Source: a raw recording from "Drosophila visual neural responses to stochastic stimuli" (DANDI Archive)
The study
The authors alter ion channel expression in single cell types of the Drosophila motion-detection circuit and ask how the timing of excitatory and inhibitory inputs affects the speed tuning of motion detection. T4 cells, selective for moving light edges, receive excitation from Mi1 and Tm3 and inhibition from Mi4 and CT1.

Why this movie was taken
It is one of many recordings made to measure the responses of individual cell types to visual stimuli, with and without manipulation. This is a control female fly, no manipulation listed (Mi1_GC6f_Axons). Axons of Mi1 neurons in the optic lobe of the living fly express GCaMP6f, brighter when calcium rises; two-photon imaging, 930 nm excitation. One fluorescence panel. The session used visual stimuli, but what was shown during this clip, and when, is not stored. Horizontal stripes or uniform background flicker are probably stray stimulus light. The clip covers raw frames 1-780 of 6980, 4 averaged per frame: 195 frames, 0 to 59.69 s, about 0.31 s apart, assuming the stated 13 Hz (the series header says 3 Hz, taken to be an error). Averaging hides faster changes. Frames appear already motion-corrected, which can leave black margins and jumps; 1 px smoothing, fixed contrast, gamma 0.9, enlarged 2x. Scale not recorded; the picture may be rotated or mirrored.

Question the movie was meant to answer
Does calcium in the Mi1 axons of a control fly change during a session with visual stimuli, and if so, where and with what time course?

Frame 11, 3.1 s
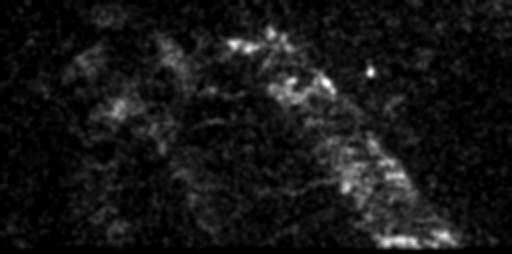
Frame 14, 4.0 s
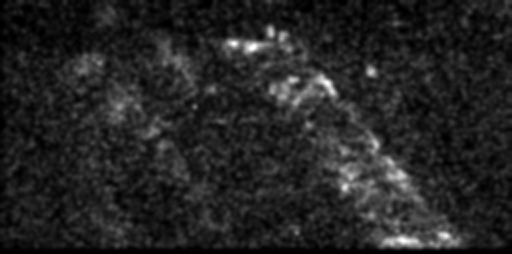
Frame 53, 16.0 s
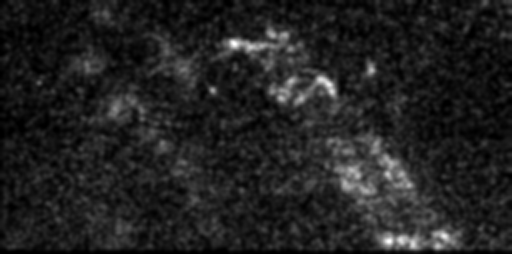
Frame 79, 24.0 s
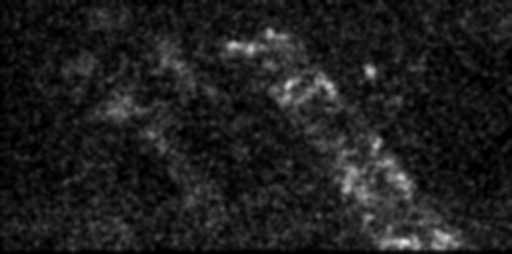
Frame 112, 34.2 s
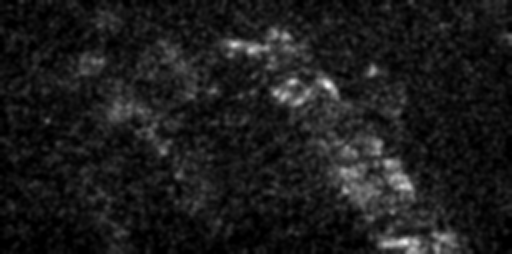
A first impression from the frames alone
The first flash recruits many Mi1 columns, but later flashes recruit only one group. Seen: at the first flash (4.3-4.6 s) the end group flares, the loop gains nearly 60% and the mid-band about 64%. From the second flash on, the loop gains 20% or less and the mid-band shows nothing clear, while the end group answers all eight. The haze rises over the whole field, but that does not show that every column was stimulated. Established: Mi1 is one cell per column and has an ON polarity with an antagonistic surround. Inference: neighbouring columns differ greatly in how much they habituate after a single flash. A first-flash startle, arousal or movement event that lifted the whole band is the main alternative. All-or-none loss in some columns, with partial loss in one, is not expected from uniform adaptation of a shared input.

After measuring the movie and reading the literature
First flash excites columns that later flashes barely reach
In one fly, the first of eight equal light flashes raised calcium along a whole row of visual neurons, but at the other seven light-ons only one end of the row answered every time; the far part answered the first flash late and rose again when that light went off, perhaps because it does not face the screen directly.

What cannot be tested comes first: this is one first flash in one fly, 0 of 5 other movies opened contain one, receptive fields and behaviour are not stored, and the source paper could not be read. The cause is therefore inferred.

Mi1 neurons repeat once per column of the fly's visual map and signal brightening. The clip opens with eight 2 s flashes of equal stray light. The first reader saw the whole band answer the first and only one end group answer the rest.

The observation holds. Of 11 adjoining strips of the band, 11 rise at flash 1. At the next seven light-ons the three end strips answer 21 of 21 times, the two loop strips 4 of 14, and the four farthest 0 of 28 clearly above threshold, with one borderline and one a frame late. The strips are not identified columns. The picture does not shift appreciably, nearly all far pixels brighten, and other haze corrections and unclipped pixels agree.

Three features were missed. The far band is late by about one averaged frame. It rises again when flash 1 goes off, in 5 of 5 far strips and 0 of 6 nearer ones, and weakly at flash 6 in 3 of 5. And later flicker raises the end group by 0.41 but the far band by 0.004, null SD 0.015.

These weaken the inference that neighbouring columns seeing the same flash habituate at very different rates. A simpler reading is that they look at different places: the end at the screen, the loop near its edge, the far strips off it. A dark-adapted eye could pass scattered light or wide-field input to the far strips at first, late, with a rise when surround drive stops. Off-screen receptive fields are the published explanation for reversed flash responses in Tm9 (PMC8371135). Published Mi1 flash responses return to baseline at light-off (PMC13211874), as the end group does and the far band does not.

Some measurements go against this reading. The loss after one flash is steeper than light adaptation easily gives. A surround account predicts a light-off rise every time, and a clear one appears at 2 of 8. The far band has peaks near 0.2 at frames 148 and 165 and a borderline delayed correlation with the flicker (p about 0.05), so it may see some of the screen. A first-flash arousal event remains the chief rival. Opening flashes from other sessions, with receptive fields mapped, would decide.

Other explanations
1. First-flash arousal, startle or neuromodulatory gain (about 20%). For: the far response is large, late and mostly at the first flash. Against: 0 of 6 nearer segments rise at light-off, and the weak far rise at flash 6 light-off is not a first-flash event. No body record, so not tested.
2. Column-specific habituation to a directly viewed flash, the first reader's inference (about 12%). For: loop falls 0.45, 0.15, 0.14, 0.07 while the end declines more slowly; the borderline haze correlation leaves some screen drive of the far band possible. Against: lag, light-off rise, no mean rise in flicker epochs.
3. Focus or motion artefact (about 7%). Against: small shift, conserved structure, nearly all far pixels rise, other structures steady. A slight regional z shift cannot be excluded.
4. Haze, clipping or display artefact (about 3%). Against: equal haze at eight flashes, frame 22 is dark, unclipped pixels and another haze correction agree.
About 8% is left for other causes.

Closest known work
Nearest: PMC8371135 (passages read). Tm9 responses to 2 s full-field flashes; a few cells show reversed sign, 'likely because their receptive fields are positioned outside the boundaries of the screen'. Same: opposite-phase flash responses in cells taken to look off-screen. Differs: Tm9 not Mi1; nothing in the passages read on a first-flash-only response or a lag along a band. Left as new: in Mi1, one late light-on response with a light-off rise at the session's first flash, nearly lost afterwards.
PMC13211874 (passages read): Mi1 GCaMP6f to 5 s flashes gives a transient, a plateau and return to baseline at light-off; screen about 80 by 55 degrees. Resembles the end group's ON transient; no first-trial or light-off response in what was read.
PMC9651947 (passages read): shared trial-to-trial gain in projection neurons, weakly tied to walking; other cells.
PMC7485980 (passages read): L2 responses to repeated 100 ms flashes; no column comparison in what was read.
PMC11450186 (passages read): luminance gain control by spatial pooling in Tm1 and Tm9; not first flashes.

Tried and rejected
Motion, haze, clipping and scan order were tested and do not explain the result. A smooth travelling wave fits no better than two classes, since delays are flat over end and loop and then step up. My earlier reading that the far light-off rise happened only once was wrong: it recurs weakly at flash 6, and the flash 2-8 light-off mean is +0.034 to +0.051 against -0.03 to +0.015 at other phases. Flicker-haze correlation is weak even for the end group (at most 0.15), so it is a poor positive control. Could the recording have made this? Four-frame averaging hides the true latency but is common to all segments. Scan order shifts rows by less than 77 ms, the wrong way for the lag. Motion correction and 1 px smoothing do not pick out flash 1. The excerpt begins with the recording, so earlier light exposure is unknown and 'first flash' means first in this file; switching on the laser about 4 s before could also affect the eye.

